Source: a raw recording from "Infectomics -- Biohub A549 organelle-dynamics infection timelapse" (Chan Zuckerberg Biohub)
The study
Live A549 human lung adenocarcinoma cells carrying a fluorescent organelle reporter and a viral-infection sensor were filmed in 3D on Mantis, a label-free and light-sheet microscope, to follow organelles with and without flavivirus infection. With this marker the record lists six uninfected fields (well B1) and six Zika fields (MOI 5, well B2).

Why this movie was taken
It is one uninfected control field, with no virus or vehicle added. Top: green = TOMM20 (mitochondria), magenta = mCherry infection sensor. Bottom: label-free phase of the same field, one plane. From general knowledge, not the record, such sensors are anchored in the endoplasmic reticulum and enter the nucleus once cut by viral protease. 66 frames, 30 min apart, from 3.5 to 36 h after the other wells were infected (taking the archive's time as the first frame); 0.186 µm per pixel. Fluorescence is a projection that may not span the cells' whole depth, reduced in size, with gamma 0.7 and fixed contrast; the brightest parts can saturate. Bleaching, drift and focus are uncorrected. Fields of a well may overlap, so they are not independent replicates. The field was not chosen for what it shows.

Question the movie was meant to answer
Without virus, how do the mitochondria, the sensor's brightness and location, and the cells' shape and number behave over about 32 h, as a baseline for the infected wells?

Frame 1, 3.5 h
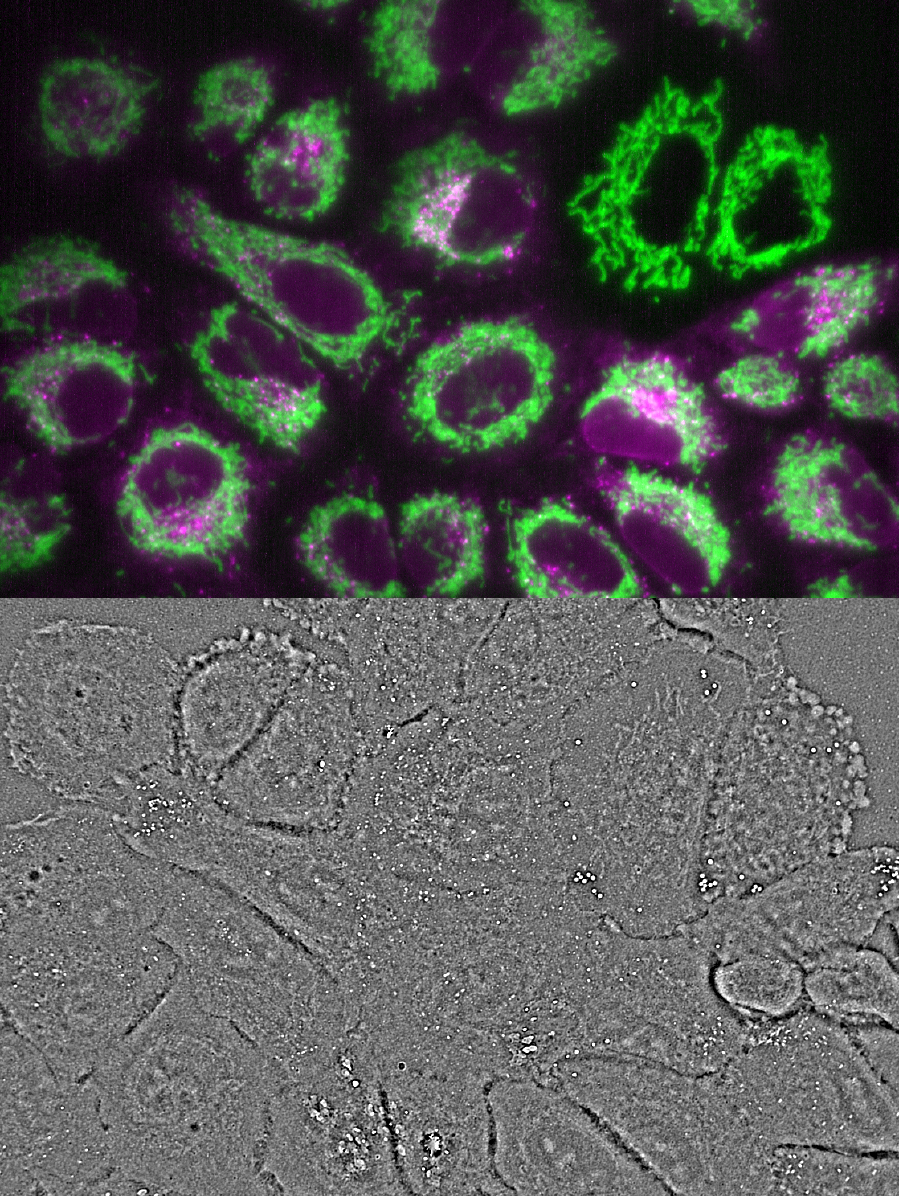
These A549 lung epithelial cells grow as a flat, nearly confluent sheet, and TOMM20, a receptor of the mitochondrial outer-membrane import machinery, outlines their mitochondria. Mitochondria in such cells normally fuse, divide and travel along microtubules, so their layout follows cell shape and the cell cycle. The mCherry sensor is probably ER-anchored until viral protease frees it to enter the nucleus; with no virus here, the film tests how far growth, crowding and division alone alter these readouts.

At the start the cells look healthy: mitochondria form dense networks of threads around intact, mostly oval nuclei, often heaped on one side. Two adjacent cells carry much brighter TOMM20, with long separate tubules, yet almost no sensor, so they probably belong to a reporter variant that lacks or silences it and cannot report infection. Elsewhere a smooth sensor signal already marks many nuclei, one strongly, but it stays below the signal of the organelle-rich cytoplasm beside them. It may be uncleaved or leaked mCherry inside, or sensor in the nuclear envelope and the ER above and below, so a visible nuclear signal is not by itself proof of infection. Sensor also gathers in juxtanuclear puncta, perhaps lysosomes or Golgi. Phase shows spread cells with ruffled or blebbed free edges, including one TOMM20-bright cell, a pair meeting at a straight boundary inside one blebbed outline, and two small, compact neighbours. Both pairs may be recent daughters, though no division has been seen yet.

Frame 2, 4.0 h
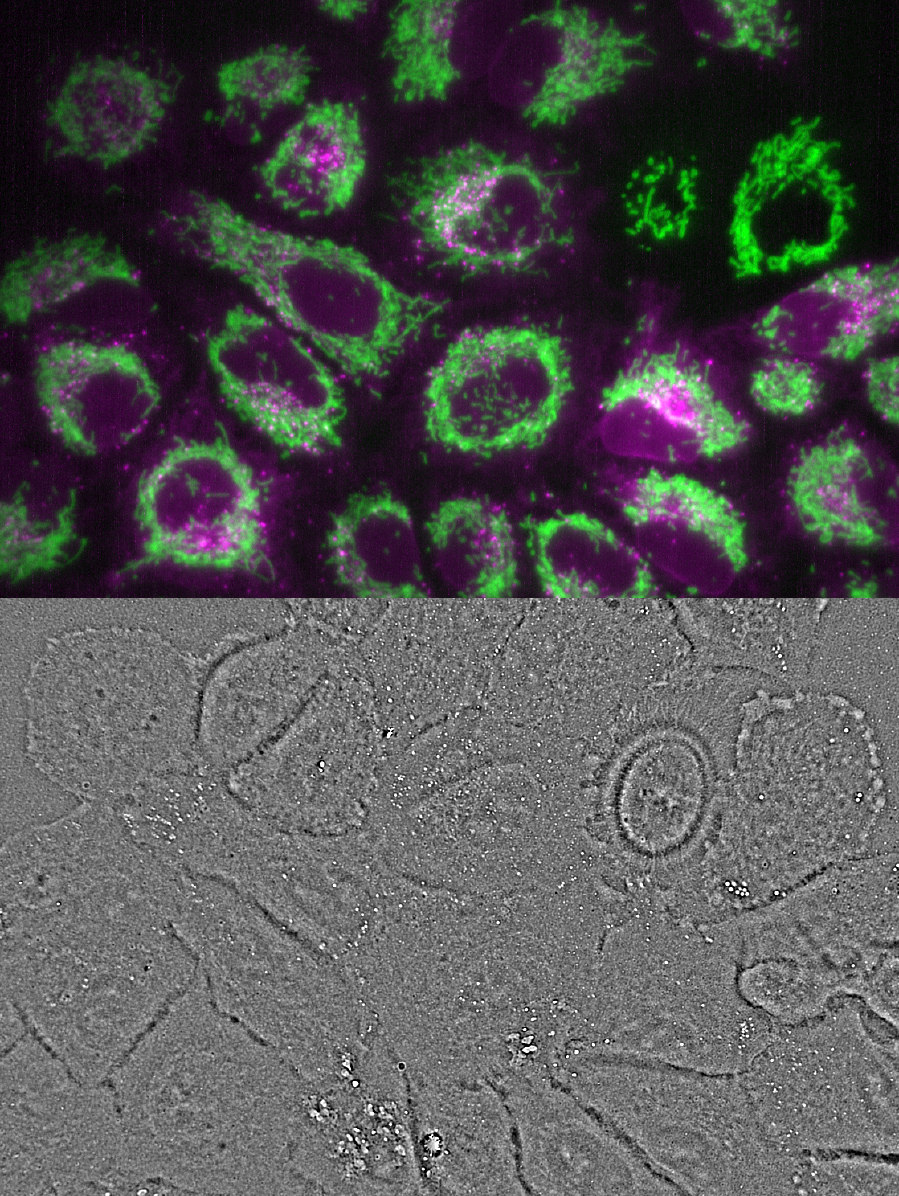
One of the two sensor-negative, TOMM20-bright cells has probably entered mitosis. Within half an hour it has pulled in from a broad, flat shape to a smooth oval, leaving a fringe of retraction fibres on the substrate, with coarse central material in phase that may be condensed chromosomes. Its long tubules are now short rods and dots around a clear centre. In other dividing cells, CDK1 drives cortical rounding and, with cyclin B1, phosphorylates the fission protein DRP1, which keeps mitochondria as short rods so both daughters inherit them [PMC11977278]; that probably applies here. The smooth outline argues against apoptosis. The apparent loss of mitochondria is not reliable, because the projection may miss part of a taller cell.

Its neighbour stays spread with tubular mitochondria, so this is a single-cell event. The small, compact cells look softer-edged, but phase contrast falls across the whole field in this frame, so this is not evidence that they are spreading; they remain small, with mitochondria packed around the nucleus. Sensor location elsewhere is essentially unchanged.

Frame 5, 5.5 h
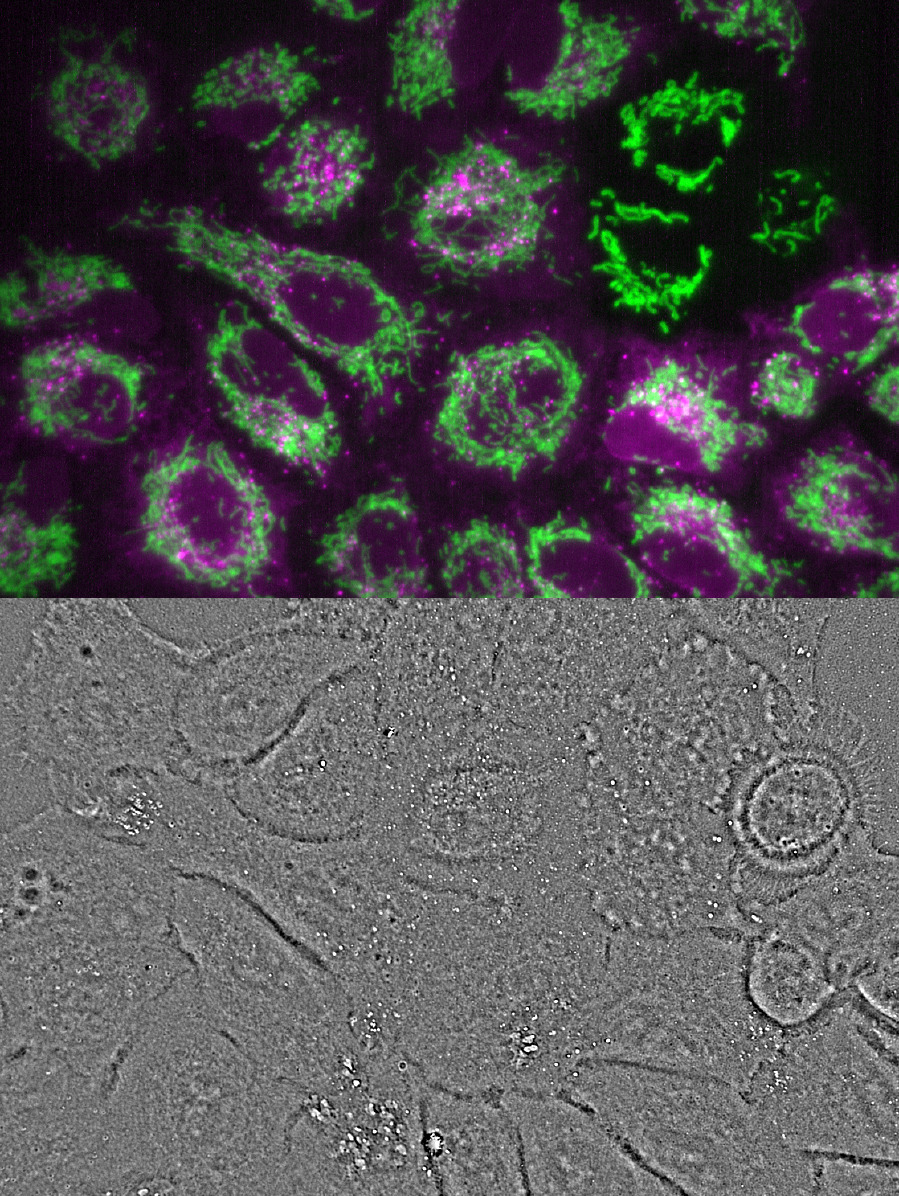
The TOMM20-bright cell has completed division, confirming that its rounding was mitosis. By 4.5 h two daughters lie side by side with a boundary between them, and they spread quickly into flat cells. Both inherit abundant mitochondria, so the sparse signal in the rounded mother was largely the projection missing part of a tall cell. Their mitochondria are short pieces at first, then by 5.0 h mostly longer tubules around a clear nuclear area. This fits fusion regaining the upper hand as CDK1 activity falls and DRP1-driven fission eases. Both daughters keep bright TOMM20 and almost no sensor, which supports a heritable variant.

The neighbour, still spread at 5.0 h, has now rounded up with retraction fibres and short mitochondria, probably entering mitosis too. Its matching reporter pattern and timing suggest the two were sisters, though lineage was not filmed.

The two small, compact cells stay round and sharply outlined, and a narrow neck appears to join them. They are probably daughters of a division before filming that are slow to spread and perhaps slow to cut their last bridge. The sensor elsewhere keeps its smooth nuclear and punctate pattern.

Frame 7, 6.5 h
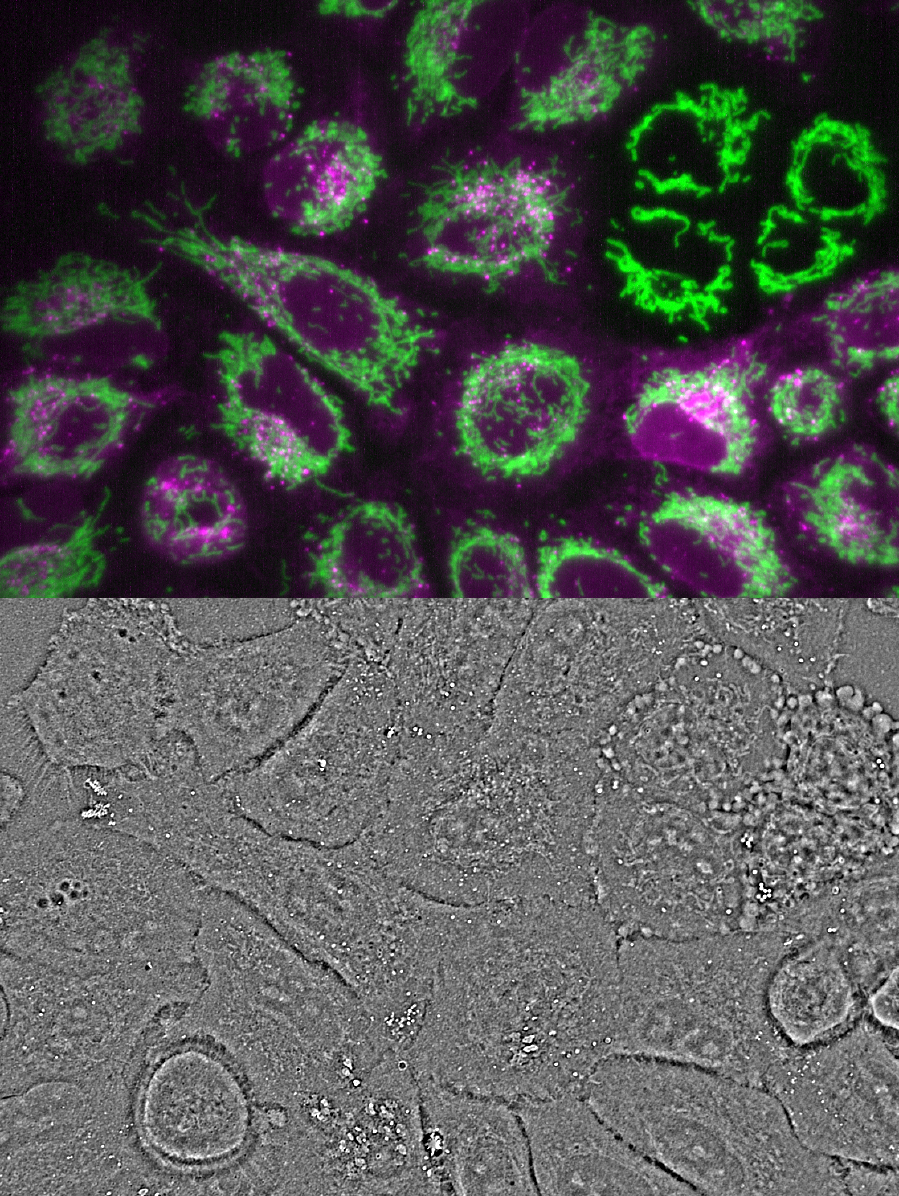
The second TOMM20-bright cell has also divided, so its rounding was indeed mitosis. By 6.0 h it is two daughters with short rods and dots of mitochondria, and by 6.5 h longer, joined tubules encircle each clear nuclear area. This repeats the first pair's recovery, again fitting fusion outpacing fission after mitosis. The daughters are covered in coarse bumps in phase, probably blebs pushed out where the membrane is weakly held by a contractile cortex, as is common when other cells exit mitosis. Their intact tubules argue against apoptosis. The earlier pair still has blebs along its edges.

A sensor-positive cell, still spread at 6.0 h, has now rounded into a smooth sphere, probably entering mitosis. Its distinct sensor-filled nucleus is no longer recognisable, and puncta and mitochondria surround a clear centre. Nuclear-envelope breakdown would mix the nuclear pool into the cytoplasm, so division alone can probably alter this readout. Elsewhere the sensor pattern is largely unchanged.

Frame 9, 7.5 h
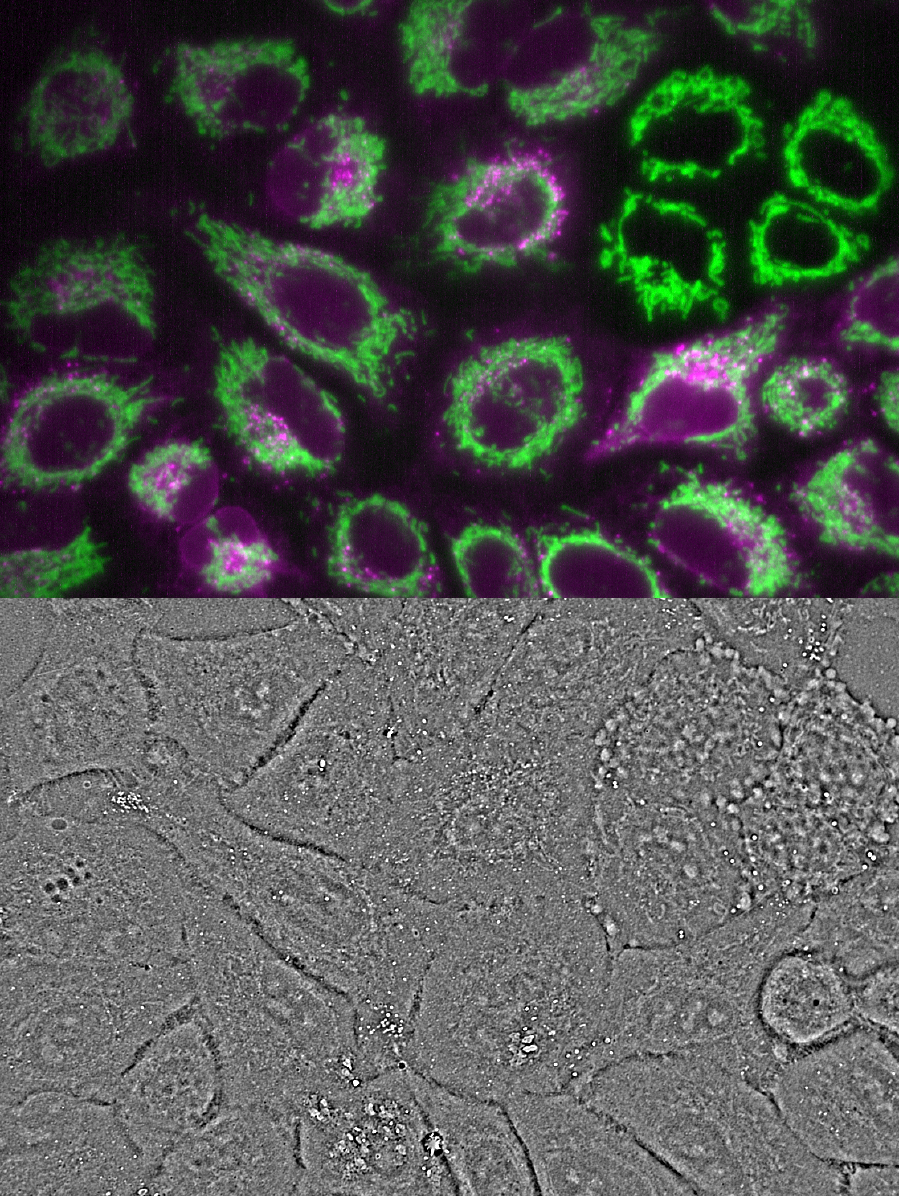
The sensor-positive cell has divided, confirming that its rounding was mitosis. By 7.0 h it is two daughters, each with mitochondria and sensor puncta arranged around its centre and no distinct nucleus. By 7.5 h both are flattening, and smooth nuclei carrying sensor have reappeared facing each other, with mitochondria and puncta heaped on the far sides. The puncta probably follow microtubules to each centrosome, as Golgi and lysosomes do in other dividing cells. The quick return of the nuclear signal has two plausible sources: soluble mCherry re-imported once the envelope reseals, or ER-anchored sensor rebuilding the envelope itself, since the envelope forms from ER. The projection cannot separate them, but either way a newly distinct nucleus can simply mean mitotic exit, without virus.

The cell with the strongest nuclear sensor has stretched into a tailed shape without losing that signal, probably by moving or being pulled. The TOMM20-bright daughters now show some thicker, curled or looped mitochondria, but focus may contribute. One compact cell is still round after four hours, but its mitochondria are threads ringing a clear nuclear area rather than scattered pieces. That argues against mitotic arrest and for a daughter that has not yet spread.

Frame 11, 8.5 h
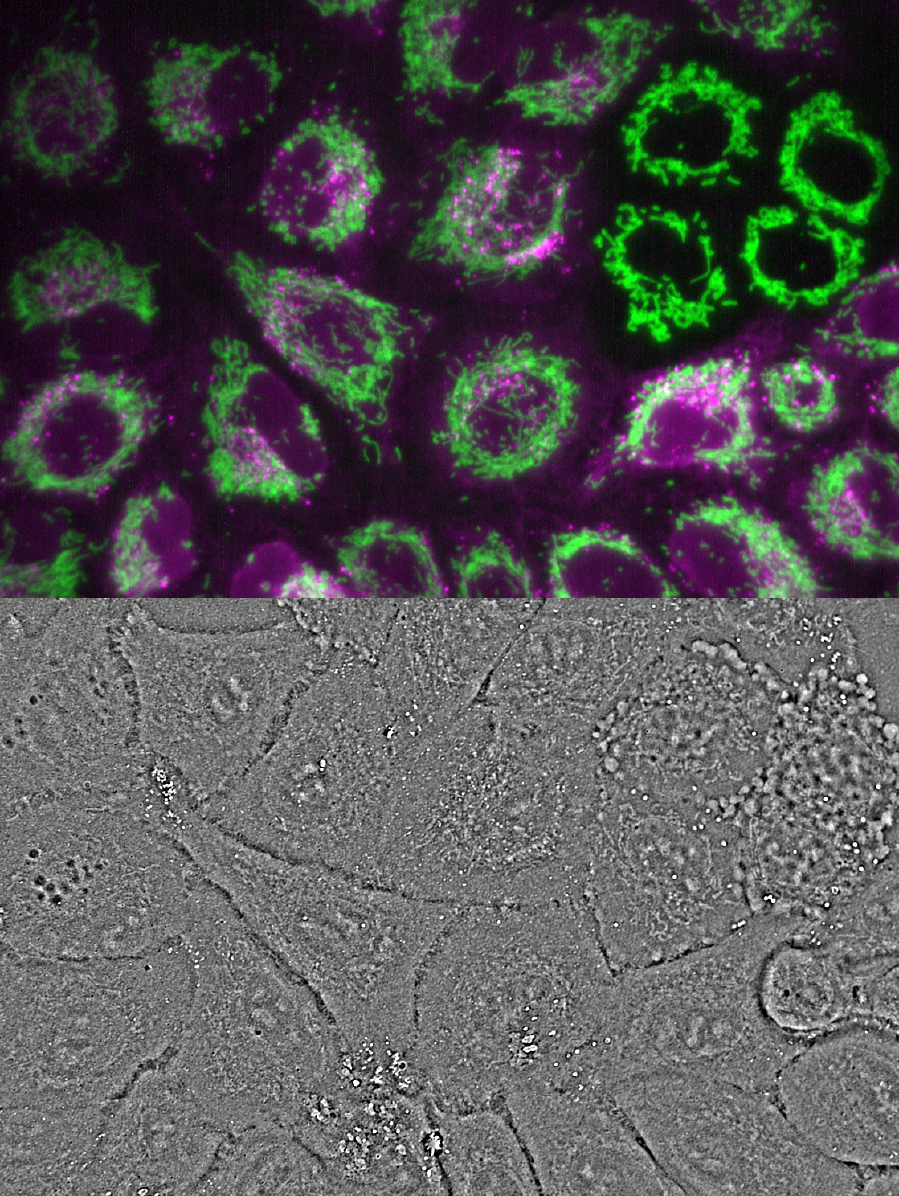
No new cell enters mitosis in this hour; the sheet is mostly consolidating its recent divisions. The sensor-positive daughters have flattened into the monolayer, losing their compact outlines by 8.5 h. Each keeps a sensor-filled nucleus facing its sister, with mitochondria still heaped on the far side, so the refilled nuclear pool persists into early interphase without virus.

In several undivided cells, mitochondrial threads and puncta now cross nuclei that looked clear at 7.5 h. Because this happens in many cells together, the projection probably samples a different depth, perhaps including mitochondria beneath or above the nucleus. It is not good evidence of mitochondrial invasion or of sensor leaving nuclei.

The cell with the strongest nuclear sensor has largely drawn in its tail and stays strongly nuclear, which favours reversible movement. The TOMM20-bright daughters keep clear nuclei, with many short or curled mitochondria, so their return to long networks is incomplete; one pair remains heavily blebbed. The compact cell is still round, its mitochondria ringing a clear centre, making prolonged weak spreading likelier than ordinary mitosis.

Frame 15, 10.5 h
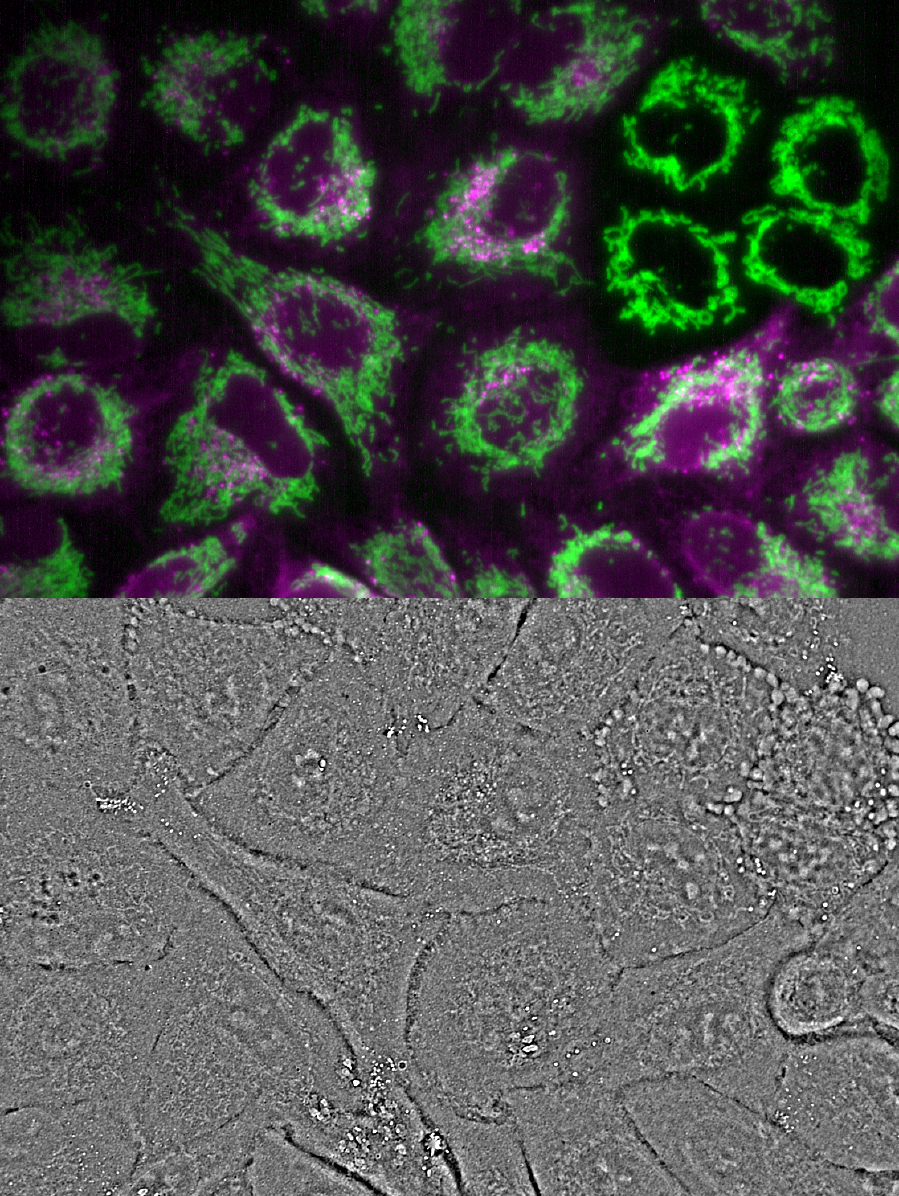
No cell divides over these two hours; the sheet remodels in interphase. The TOMM20-bright daughters keep curled, looped tubules packed around clear nuclei. The loops look somewhat thicker, but overall connectedness does not change clearly between 8.5 and 10.5 h, so most rejoining had already happened soon after division, and fusion and fission are probably near balance. Spread along microtubules is still limited, since neighbours have longer threads reaching outward.

One pair remains densely blebbed more than four hours after division, and one mother cell was blebbed before it divided, so mitotic exit alone, which I proposed earlier, no longer explains the blebs; lasting cortical contractility or weak membrane attachment is possible.

A spindle-shaped cell narrows and lengthens, drawing aligned mitochondria into both ends, as expected if microtubules carry them along its axis. The cell with the strongest nuclear sensor extends a process again without losing nuclear signal. Beside the TOMM20-bright group, a nucleus crossed by threads at 8.5 h looks clearer from 10.0 h, supporting a changing sampled depth rather than invasion. The compact cell's mitochondrial ring is slightly broader, but the cell remains round.

